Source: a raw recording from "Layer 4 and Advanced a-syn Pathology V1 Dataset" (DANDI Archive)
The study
Alpha-synuclein preformed fibrils, which seed Lewy-like aggregates, were injected into mouse primary visual cortex (V1), and neuronal calcium was imaged there in living mice. One group was imaged at 3-6 months to follow layer 4; the Thy1-jRGECO1a group, at 11-13 months, to study advanced pathology.

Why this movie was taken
It is one of many runs, not chosen for what it shows. It is a spontaneous activity run (labelled spont03) in live Thy1-jRGECO1a mouse 1235, 11 months after injection; the file does not say whether it received fibrils or was a control. Two-photon imaging of jRGECO1a, a red calcium indicator in excitatory neurons that brightens when they fire; it does not label aggregates. Left: fluorescence, fixed contrast. Right: same field, rise above each pixel's 30th percentile in this clip, black 0% to white +40%; fine speckle is noise, embossed edges are tissue motion. The clip runs 0 to 59.6 s, 150 frames about 0.4 s apart, each averaging 4 raw frames (10 per second), from the middle of a 3000-frame run. Frames were rigidly aligned (up to 3 px) and smoothed in space and time, so brief events are blurred. Scale not recorded; the picture may be rotated or mirrored.

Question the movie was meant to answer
What spontaneous calcium activity, if any, occurs in this field of V1, and where and when?

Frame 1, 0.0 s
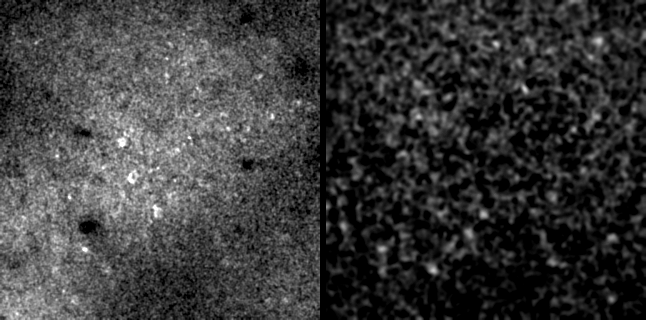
Excitatory neurons of the visual cortex fill this field, their cell bodies embedded in neuropil, the dense felt of dendrites and axons through which they excite one another. When a neuron fires, calcium enters through voltage-gated channels and jRGECO1a brightens within tens of milliseconds, then fades as calcium is pumped out, with a half-decay of only about 0.1-0.2 s after visual responses in Thy1-jRGECO1a lines (PMC6181368). The averaging used here stretches such an event to about a second. Without a visual stimulus, firing comes from recurrent cortical and thalamic drive and shifts with arousal. Fibril-seeded alpha-synuclein could disturb this by impairing synapses or killing neurons, but this mouse's treatment is unknown and aggregates are unlabelled, so the run probes activity, not pathology directly.

At this moment the network looks mostly quiet. Diffuse neuropil signal dominates, and only a few somata stand out; one is ring-shaped, as expected when the indicator fills cytoplasm but spares the nucleus. The small bright puncta may be processes, indicator held in lysosomes (known for jRGECO1a, PMC4846379) or age-related lipofuscin, so brightness alone does not mean firing. Dark rounded gaps are probably blood vessels, which lack indicator. In the rise map, a few compact spots in the lower part of the field stand slightly above the speckle; they could be weak calcium signals in small structures, but one frame cannot separate them from noise.

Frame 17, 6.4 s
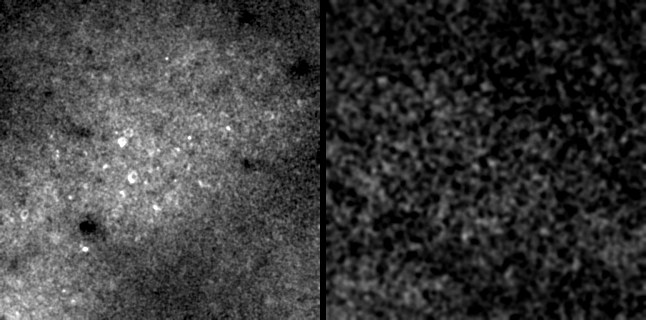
Individual neurons or small processes fire here sparsely and out of step, while most of the labelled population stays silent. Between about 0.8 and 2 s, three compact spots stand up along the upper part of the field; one of them is already present at 0 s. A spot near a lower corner peaks at 2 s and another, on the far side, at about 2.8 s. A rounded body farther out then brightens from 3.6 to 4.4 s, peaking at 4.0 s, and a lower-field spot follows from 4.4 to 5.2 s. Each lasts about a second, which fits calcium entering during a few spikes and then being cleared once the smoothing is allowed for. Their scatter suggests weak, independent drive rather than a shared network burst. By 6.4 s no focal rise stands out.

The rings and bright puncta near the centre remain bright without a matching rise, so they probably report resting indicator. The neuropil lifts by about 5% across the field at 4.4 s and is back to rest by 5.2 s, with landmarks steady, so a brief shared input is possible; a second lift is starting at 6.4 s. The brightest lower spot flagged at 0 s fades over the next 0.8 s, so it may have been the tail of a transient rather than noise.

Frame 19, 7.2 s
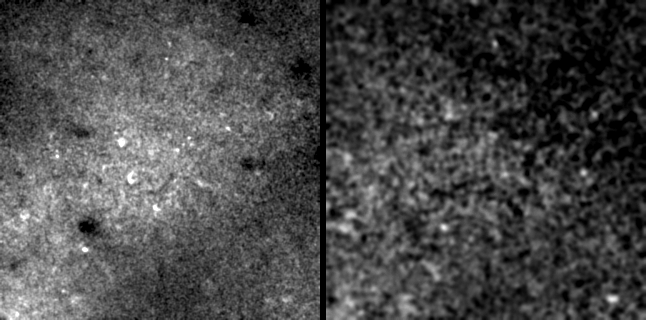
The neuropil over the centre, left and lower field brightens together, probably a shared rise in synaptic and axonal activity, and then the brain shifts in depth. The diffuse rise starts at about 6.4 s and reaches roughly 8% by 7.2 s, while the far upper corner stays low. Rings and puncta are unchanged through 6.8 s, so movement does not explain how the rise begins. A regional input, perhaps linked to arousal, would fit.

By 7.2 s, a small ring-shaped soma and several puncta near the centre have faded, the larger ring has become a crescent, and a thin process, probably a dendrite or axon, has come into view. Firing would not remove cells like this, so the animal probably moved and a neighbouring plane is now imaged. The new focal rises, including those by the left edge, below centre and near a lower corner, could therefore be structures entering focus rather than calcium transients. Their persistence after the tissue settles would help separate the two.

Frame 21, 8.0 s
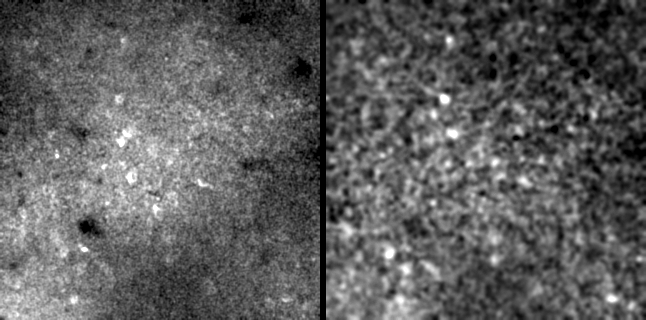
The cortex is still moving through the imaging plane, so most of what brightens here is probably different tissue coming into focus rather than neurons starting to fire. A small ring-shaped soma above the central cluster is faint at 7.6 s and distinct by 8.0 s, and a second bright body emerges beside an already bright cell. Meanwhile several puncta on the far side of the centre fade, the central crescent closes toward a ring, and the short process nearby sharpens. Gains and losses together fit a change of depth, though the newly visible somata could also be active.

The diffuse rise now reaches the upper corner that was low at 7.2 s. Spreading neuropil activity, perhaps with arousal or movement, could do this, but so could a brighter plane, so the earlier regional-input reading is weaker. The spot near the lower corner and a curved process in the lower field persist throughout, as refocused structures would, while the spot below centre fades. None is a secure calcium transient.

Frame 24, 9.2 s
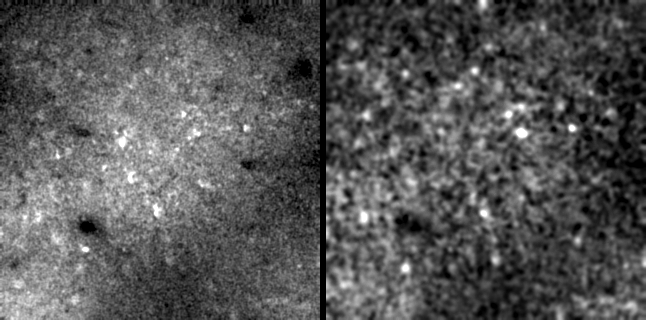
The neuropil rise crests at 8.4 s, about 16% above rest across the field, and is declining by 9.2 s, while the cortex is still imaged at a displaced depth. The plane is only partly recovering: puncta on the far side of the centre that had faded by 8.0 s partly return by 9.2 s, but others nearby stay dim. The small ring-shaped soma above the central cluster is fading at 8.4 s and lost by 8.8 s, along with the extra body beside the bright cell, while the thin process dims. Such exchange fits movement of the brain, so most of the compact changes show which structures are in focus, not which neurons are firing. Some returning puncta have dark partners in the rise map, suggesting that they are also displaced sideways; a calcium rise in them is not excluded.

The rise ebbs faster than the plane recovers, dropping to about 12% by 9.2 s, least in the far upper part. Brief arousal-linked input followed by calcium clearance would do this, and movement may have added to it. A spot over a cell below centre strengthens at 8.8 s and persists, but its timing leaves firing and refocusing unresolved.

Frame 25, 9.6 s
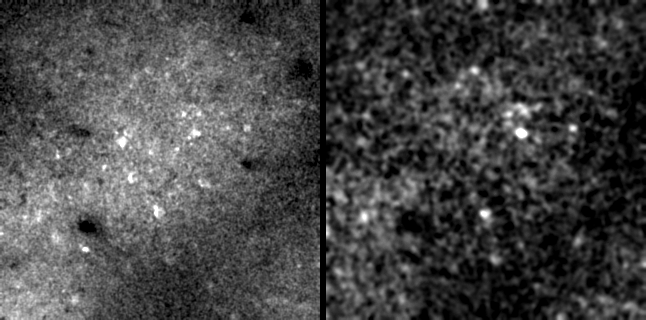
The neuropil signal falls back toward its resting level across the centre and lower field, from about 15% above rest at 8.8 s to 7% by 9.6 s, ending the diffuse rise that began near 6.4 s. The imaging plane has only partly recovered, since landmark puncta on the far side are still dim, so refocusing alone does not explain the decline. Calcium clearance after a brief shared input fits better. On the far side of the centre, one punctum dims while two others emerge, so refocusing remains the likelier cause of the compact changes.

The compact spot near the lower corner, present since 7.2 s, is lost by 9.6 s, and the one by the left edge weakens. Their decline alongside the haze fits structures leaving focus, although decaying calcium would look similar.

Two spots outlast the haze: a bright punctum on the far side of the centre and the spot over the cell below centre. They are now the best candidates for local calcium elevation, but that cell's outline has also changed slightly, so displacement remains possible. Fading over the next second would favour firing if the surrounding structures hold still.

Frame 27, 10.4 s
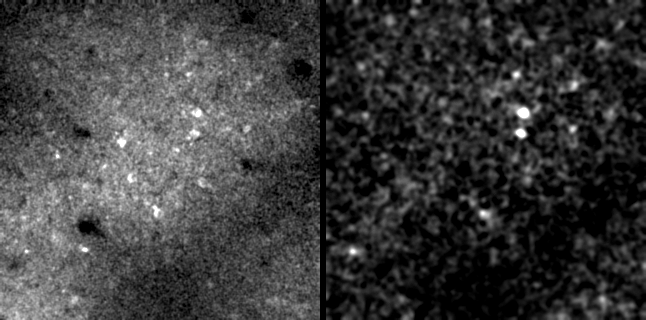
The diffuse neuropil signal finishes subsiding while a few compact structures stay bright or brighten, so from here local changes are no longer riding on a field-wide rise. The neuropil is near rest although the plane is still displaced, which shows that the earlier rise was not simply the brightness of a different plane. On the far side of the centre, one punctum of a close pair strengthens at 10.0 s and becomes larger and brighter by 10.4 s, while its partner fades. The bright spot just below them holds throughout. A new small spot near the lower left corner is faint at 10.0 s and clear at 10.4 s, with a matching punctum in the fluorescence.

These could be calcium entering single neurons or processes, since the rises are separate and compact. However, the paired punctum's loss, a dark vessel profile that sharpens near the far edge and landmark puncta that remain dim show that the tissue has not settled. The spot over the cell below centre holds to 10.0 s, then weakens as that cell's outline narrows, so its fading does not favour firing over refocusing. The left-edge spot is gone by 10.0 s, along with the haze.

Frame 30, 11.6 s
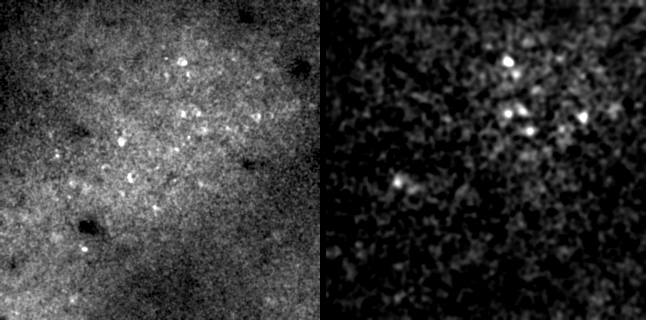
The cortex appears to shift through the imaging plane again, so the cluster of new spots on the far side of the centre probably reflects different structures in focus more than new firing. The bright punctum and its lower neighbour hold through 10.8 s. By 11.2 s the lower spot has stretched into a bar, and by 11.6 s it lies farther out; meanwhile the upper punctum dims as a partner appears beside it. A small rounded soma above them emerges at 11.2 s and strengthens, another spot appears farther out at 11.6 s, and a blurred body rises left of centre. Two vessel profiles also lose definition, which spikes would not cause.

The upper punctum's fading therefore fails the test for firing set earlier, because its surroundings did not hold still. The neuropil shows no clear field-wide rise this time, so a shift need not brighten it; arousal-linked input remains possible for the earlier haze, although the two shifts may differ. The emerging soma could also be active, but appearance alone cannot show it.

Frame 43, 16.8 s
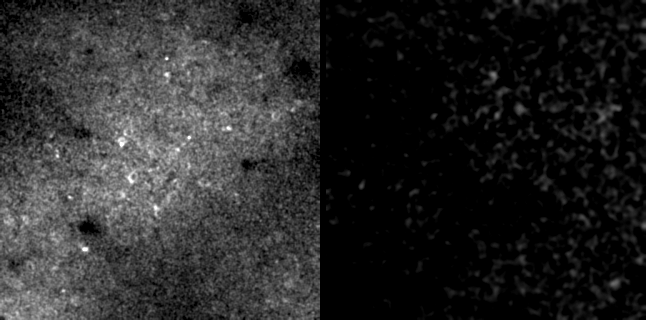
The cortex settles back to its earlier imaging depth by about 14 s and focal signals become sparse, with two good candidates for real firing. On the far side of the centre, the upper rounded soma and two lower spots hold their places from 11.6 to 13.2 s, while close neighbours fade and another spot appears farther out by 13.2 s. All the strong spots are essentially gone by 14.4 s, just as the landmark puncta regain their usual brightness. A joint loss timed to that recovery fits structures leaving focus together; a small group of co-active neurons is not excluded.

In the steadier tissue afterward, a rounded body, probably a soma, brightens near the far lower corner at 16.0 s. It is inconspicuous at 15.2 s and faint again by 16.8 s, while nearby cells and vessels change little, as a brief somatic calcium transient would. A weaker spot in the lower field rises at 15.2 to 15.6 s at the very place that was bright at 0 s, so it is probably a structure with recurring calcium signals. The neuropil is lower at 16.8 s, especially on the left, perhaps from reduced background activity or slight defocus.

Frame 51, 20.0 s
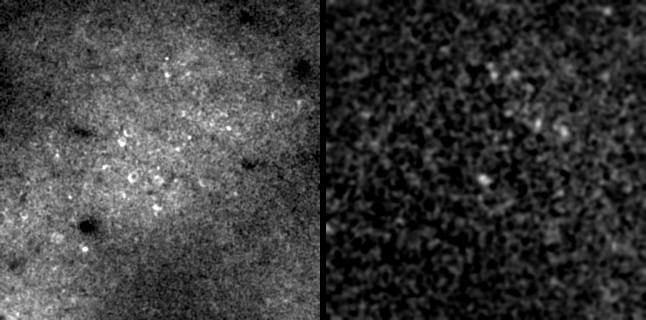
The neuropil begins another diffuse rise, after a few compact structures brighten in turn against a quiet background. A rounded body toward the far edge, probably a soma, climbs from 17.2 s, is bright at 18.0 and 18.4 s and nearly faded by 18.8 s, as brief spiking and calcium clearance would produce. A small spot in the upper field weakens over the same steps, and a lower-field punctum flashes at 18.8 to 19.2 s and is gone by 19.6 s. Their scatter again suggests sparse, independent firing, and landmark puncta and rings hold their brightness throughout.

By 19.6 s the haze is field-wide, and it strengthens at 20.0 s, climbing about 9% above the low at 18.4 s. Because the landmarks stay steady, unlike at 8 s, shared synaptic input, perhaps with arousal, is the likelier cause. A ring-shaped soma beside the central ring brightens abruptly at 20.0 s. A faint ring is visible at the same place when it is quiet, so this cell was probably in the plane all along and is now firing.

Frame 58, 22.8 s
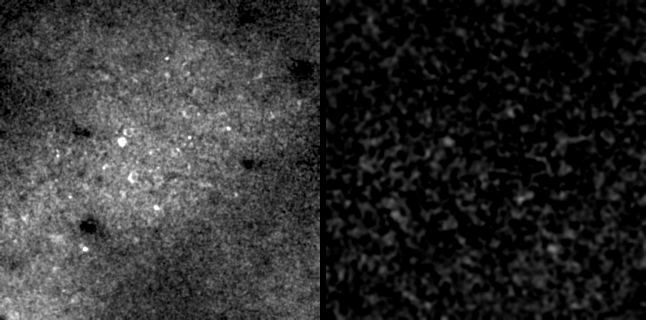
The diffuse neuropil rise peaks near 20.4 s and has subsided by 21.6 s, a decline that fits calcium clearance after a brief shared synaptic input. Landmark puncta keep their brightness through the peak and the fall, so movement in depth is a weak explanation. Spots in the upper field and on the far side of the centre fade over the same steps, as structures riding on the same input would.

The ring-shaped soma that appeared at 20.0 s is strong to 20.4 s, weakens at 20.8 and 21.2 s, returns at 22.0 s and is lost by 22.8 s. Two bouts of spikes about 1.6 s apart would look like this. The central ring beside it tends to narrow to a crescent when this soma fades and to fill out when it returns, so a very small wobble in focus, or a second cell active beside it, may contribute. With the wider tissue steady, firing is the better reading.

A small body above the centre rises at 21.6 to 22.0 s and fades by 22.4 s, as a brief transient might. The bright cell left of centre grows rounder and brighter from 22.4 s, with only a modest rise at 22.8 s, so firing and refocusing remain unresolved.

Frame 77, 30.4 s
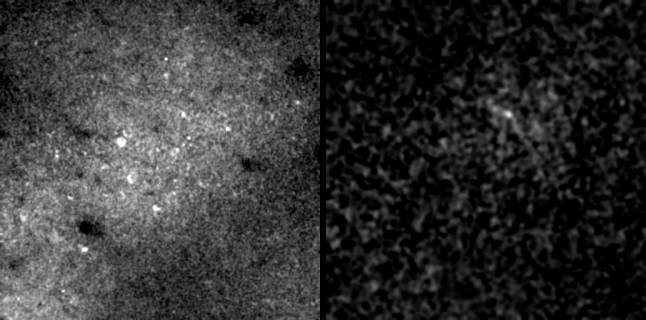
Sparse, scattered activity resumes in steady tissue, with some sites firing more than once, and then an elongated structure, probably a dendrite or axon, brightens above the centre. A spot beside the lower vessel rises at 24.0 s and again at 27.2 to 27.6 s. A lower-field spot, at the place that was bright at 15.2 s, rises at 24.4 to 24.8 s and again at 26.4 to 26.8 s. At 28.0 s several separate spots are up together, including a close pair below and to the far side of the centre. One of the pair, a small ring-shaped soma, remains at 29.2 s while its partner is gone. Repeats at fixed places and differing lifetimes fit individual neurons or processes firing independently.

By 30.4 s a bright punctum lies along a thin linear rise within a local haze, as calcium entry in a process amid active neuropil could look. Landmark puncta keep their brightness, so refocusing is the weaker explanation. The bright cell left of centre stays bright without a lasting rise, favouring resting indicator over sustained firing.

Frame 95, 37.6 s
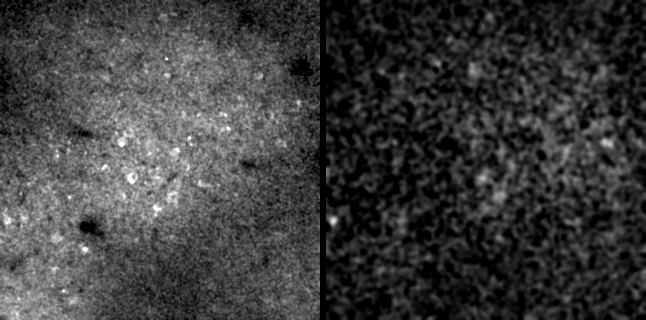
A few neurons fire close together near the end of this interval, led by the soma beside the central ring that brightened near 20 to 22 s. It is inconspicuous at 35.2 s, bright from 36.4 to 37.2 s and much weaker by 37.6 s, as a few spikes followed by calcium clearance would look. A small body in the upper field rises and falls in the same frames, and a lower-field structure is up at 36.0 to 36.4 s. Landmark puncta hold their brightness and the central ring stays full as the soma fades, so firing is much likelier than refocusing.

Before this, the linear rise above the centre peaks at 30.8 s, with two puncta along the process inside a rounded patch of haze, and is lost by 31.6 s. A punctum at the same place is up again at 32.8 s within a regional haze. Repeated calcium entry into a dendrite and its surrounding neuropil, or the blurred glow of an active cell just out of the plane, could produce this. The neuropil is then quiet at 34.0 and 35.2 s, with two separate lower-field spots at 34.0 s.

From 36.0 s the neuropil climbs, reaching about 5% above rest and about 7% from the 34.8 s low by 37.2 s, strongest toward the far upper side. Shared input therefore accompanies this firing.

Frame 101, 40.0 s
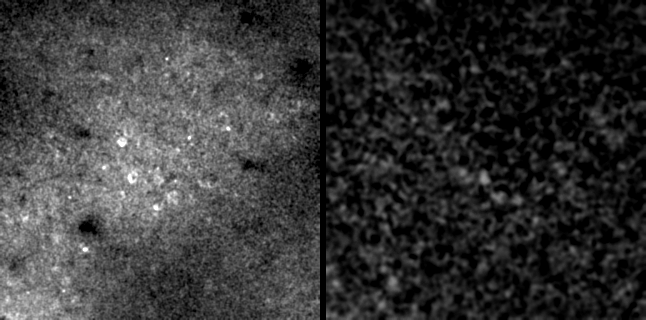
A staggered group of neurons fires across the centre and far side within about two seconds, the closest this network has come to a burst. A soma between the centre and the far side is strong at 38.0 to 38.4 s and nearly gone by 39.2 s. A rounded body farther out, at the place that fired near 4 s, is strong from 38.4 to 39.2 s and lost by 39.6 s. The soma beside the central ring then fires a second time, from 38.8 to 39.6 s, about two seconds after its last bout. The upper-field body that rose with it before does so again, and a second ring pressed against the central ring is clear by 39.2 s and nearly gone by 40.0 s.

Each rise lasts about a second, as a few spikes followed by calcium clearance would look. The lower vessel becomes rounder, but landmark puncta hold their brightness and two cells repeat their pairing at fixed places, so firing is likelier than a passing change of focus. The neuropil is raised with them, about 7% above rest over the far upper side from 37.2 to 38.8 s, and returns to rest there by 40.0 s; the lower left dips briefly at 38.8 s. A loosely linked burst carried by shared input therefore fits, although a small movement cannot be excluded.

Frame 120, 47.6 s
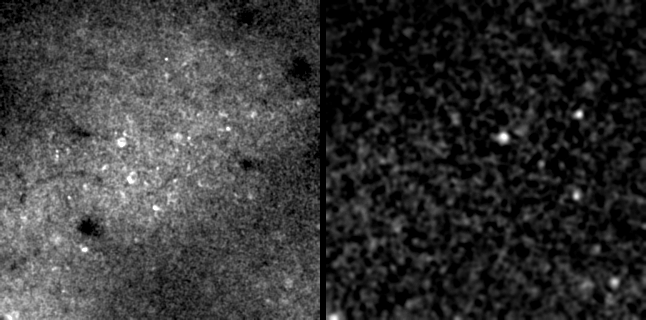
One neuron on the far side of the central cells probably fires in two separate bouts about 5 s apart. Its rounded body, likely a soma, rises at 42.0 to 42.4 s, is back at background at 44.0, 45.2 and 46.4 s, then rises more strongly at the same place from 46.8 to 47.6 s. Separate spike bouts with calcium clearance between them would look like this. A lower-left structure that flashed at 18.8 s rises too, peaking at 42.8 s and gone by 43.6 s.

Other compact rises join the second bout, two farther toward the far side and others in the lower corners. One of these is the rounded body near the far lower corner that fired at 16.0 s, back at the same place, so a few neurons may be briefly co-active. A dark curved line, perhaps a capillary, sharpens at 47.2 to 47.6 s, which hints at a slight local change of depth. Puncta elsewhere keep their brightness, so firing remains the better reading.

The neuropil is raised by about 4% at 42.4 s, falls to a low by 45.2 s and recovers weakly, mostly in the lower field, by 47.6 s. The stronger soma rise therefore comes with only a modest shared input.

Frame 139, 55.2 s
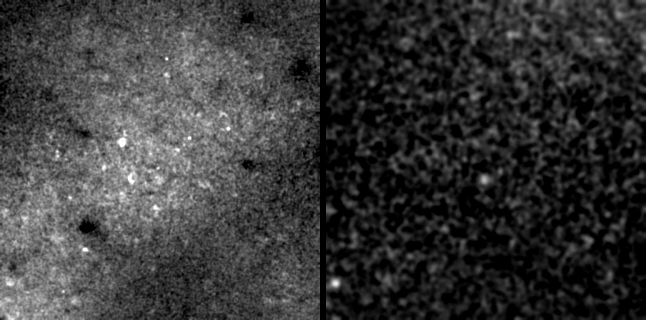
The local network falls nearly silent for several seconds, then two compact rises appear by 55.2 s. All the strong spots seen at 47.6 s, including the soma that rose twice, are gone by 48.8 s. They have already sunk by 48.0 s, while the dark curved line is still visible, so calcium clearance explains their loss at least as well as refocusing. The lower-left structure that peaked at 42.8 s gives weaker rises at 48.0 and 52.0 to 52.4 s, so the silence is not complete.

The neuropil reaches a low at about 49.2 to 49.6 s, lifts briefly across the field at 52.4 s, most in the lower left, dips by 53.2 s and rises again by 55.2 s on the far upper side. Background synaptic activity may be returning unevenly. The small ring-shaped soma beside the bright cell is visible from 51.2 to 54.0 s and lost by 55.2 s, while other landmarks hold, so this may be its own change rather than drift of the whole field.

At 55.2 s the soma beside the central ring, which fired near 20 and 36 to 39 s, brightens moderately, and a body near the lower left corner more strongly. Both are probably firing, though a small local shift cannot be excluded.

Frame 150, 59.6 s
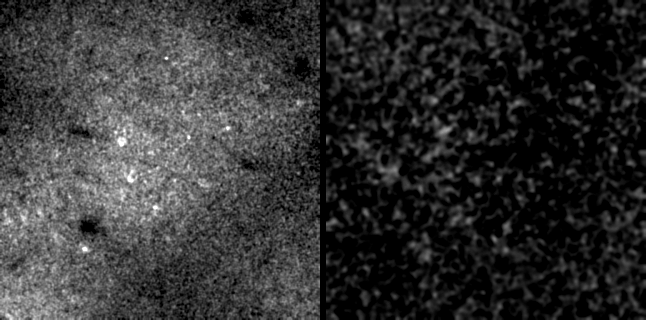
The local network again shows only brief, scattered rises, then ends without a clear focal event. The soma beside the central ring peaks at 55.6 to 56.0 s. By 56.8 s the remaining rise is a weaker spot lying slightly to one side, perhaps a neighbouring structure, and by 57.6 s it is gone. A few spikes followed by calcium clearance would last about this long, and landmark puncta hold their brightness, so firing is likelier than drift even though the small ring-shaped soma near the bright cell returns by 56.8 s.

The lower-left body is nearly gone by 56.0 s, when a lower-field spot that was also bright at 4.8 and 28.0 s is up for about half a second. The punctum on the process above the centre brightens again at 56.4 s. The small ring-shaped soma below and to the far side of the centre, up at 28.4 and 39.2 s, flashes at 58.8 s and is lost by 59.6 s. A structure at the far edge at 57.6 to 58.0 s lies on the margin of the aligned image and is hard to trust.

The neuropil dips near 57.2 s, then recovers weakly, mainly on the left, where returning synaptic activity would fit. Overall, the clip supports sparse, mostly asynchronous activity in a few neurons that fire repeatedly, with one loosely linked group at 36 to 39.6 s and no proven network burst.

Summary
Excitatory neurons in V1 sit in a felt of dendrites and axons. Spikes let calcium in, jRGECO1a brightens, and the signal fades within a fraction of a second as calcium is cleared, stretched here to about a second by averaging. Most of the population stays near rest, and compact rises appear sparsely and mostly out of step. Several sites fire repeatedly at fixed places. A soma beside the central ring, faintly visible at rest, brightens at 20.0-20.8, 22.0, 36.4-37.2, 38.8-39.6 and 55.2-56.0 s; a far-side soma at 42.4 and 47.2 s; a body in the far lower corner at 16.0 and 47.2 s; and a small ring soma at 28.4, 39.2 and 58.8 s. A staggered group brightens at 36-39.6 s, probably a loosely linked burst.

The neuropil rises by about 16% at 8.4 s, by about 6% at 20.4 s and by about 5% at 36.8-37.6 s, and is low at 16.8-18.4, 45.2 and 49.6 s. Shared synaptic drive, perhaps arousal-linked, could do this. The cortex clearly moves through the imaging plane once, from about 7.2 to 14 s, when cells and puncta are exchanged; compact events in that window are not trustworthy. Outside it landmarks hold nearly steady.

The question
The movie answers in good part. It supports sparse, brief, recurrent activity in a small set of somata and processes, scattered across the field, with one loose group and no proven network burst. The rise at 16.0 s near the far lower corner and those beside the central ring at 36.4 and 38.8 s are among the cleaner ones, because surrounding structures hold and the same places rise again. The strong spots at 8-13 s accompany a depth shift. At 59.6 s no secure event appears. Spike counts, neuron identities and any effect of alpha-synuclein cannot be determined; in somatosensory cortex, fibril-seeded mice showed more spontaneous activity and synchrony (PMC8643497), but this mouse's treatment is unknown.

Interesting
1. The largest neuropil rise begins at 6.4 s, before the tissue shifts, and is nearly over by 10.4 s, while the plane is still displaced; the 20 s rise comes with no clear shift. Another run from the same mouse shows comparable rises with steady landmarks. A shared neural input, perhaps with arousal that also moved the animal, is the likelier cause. Confidence is moderate. Record running and pupil size, with a calcium-independent structural marker and volumetric imaging.

2. At 36-39.6 s several somata fire in turn on a raised neuropil, and two of them pair twice, at 36.4-37.2 and 38.8-39.2 s. They may belong to one local recurrent group, or share the same input. Confidence in the firing is moderate to good, in a shared circuit low. Test whether the same cells pair again over longer runs, with simultaneous electrical recording of spikes and local field potential.

3. A punctum below the lower vessel stays bright from 0.0 to 59.6 s without a matching rise. It may be lysosomal indicator, which forms calcium-insensitive puncta with jRGECO1a (PMC4846379), or lipofuscin, which matters in an aged brain. Confidence is high that it persists, low about its identity. Test its emission spectrum and, in matched tissue, stain for LAMP1, the indicator and phosphorylated alpha-synuclein.

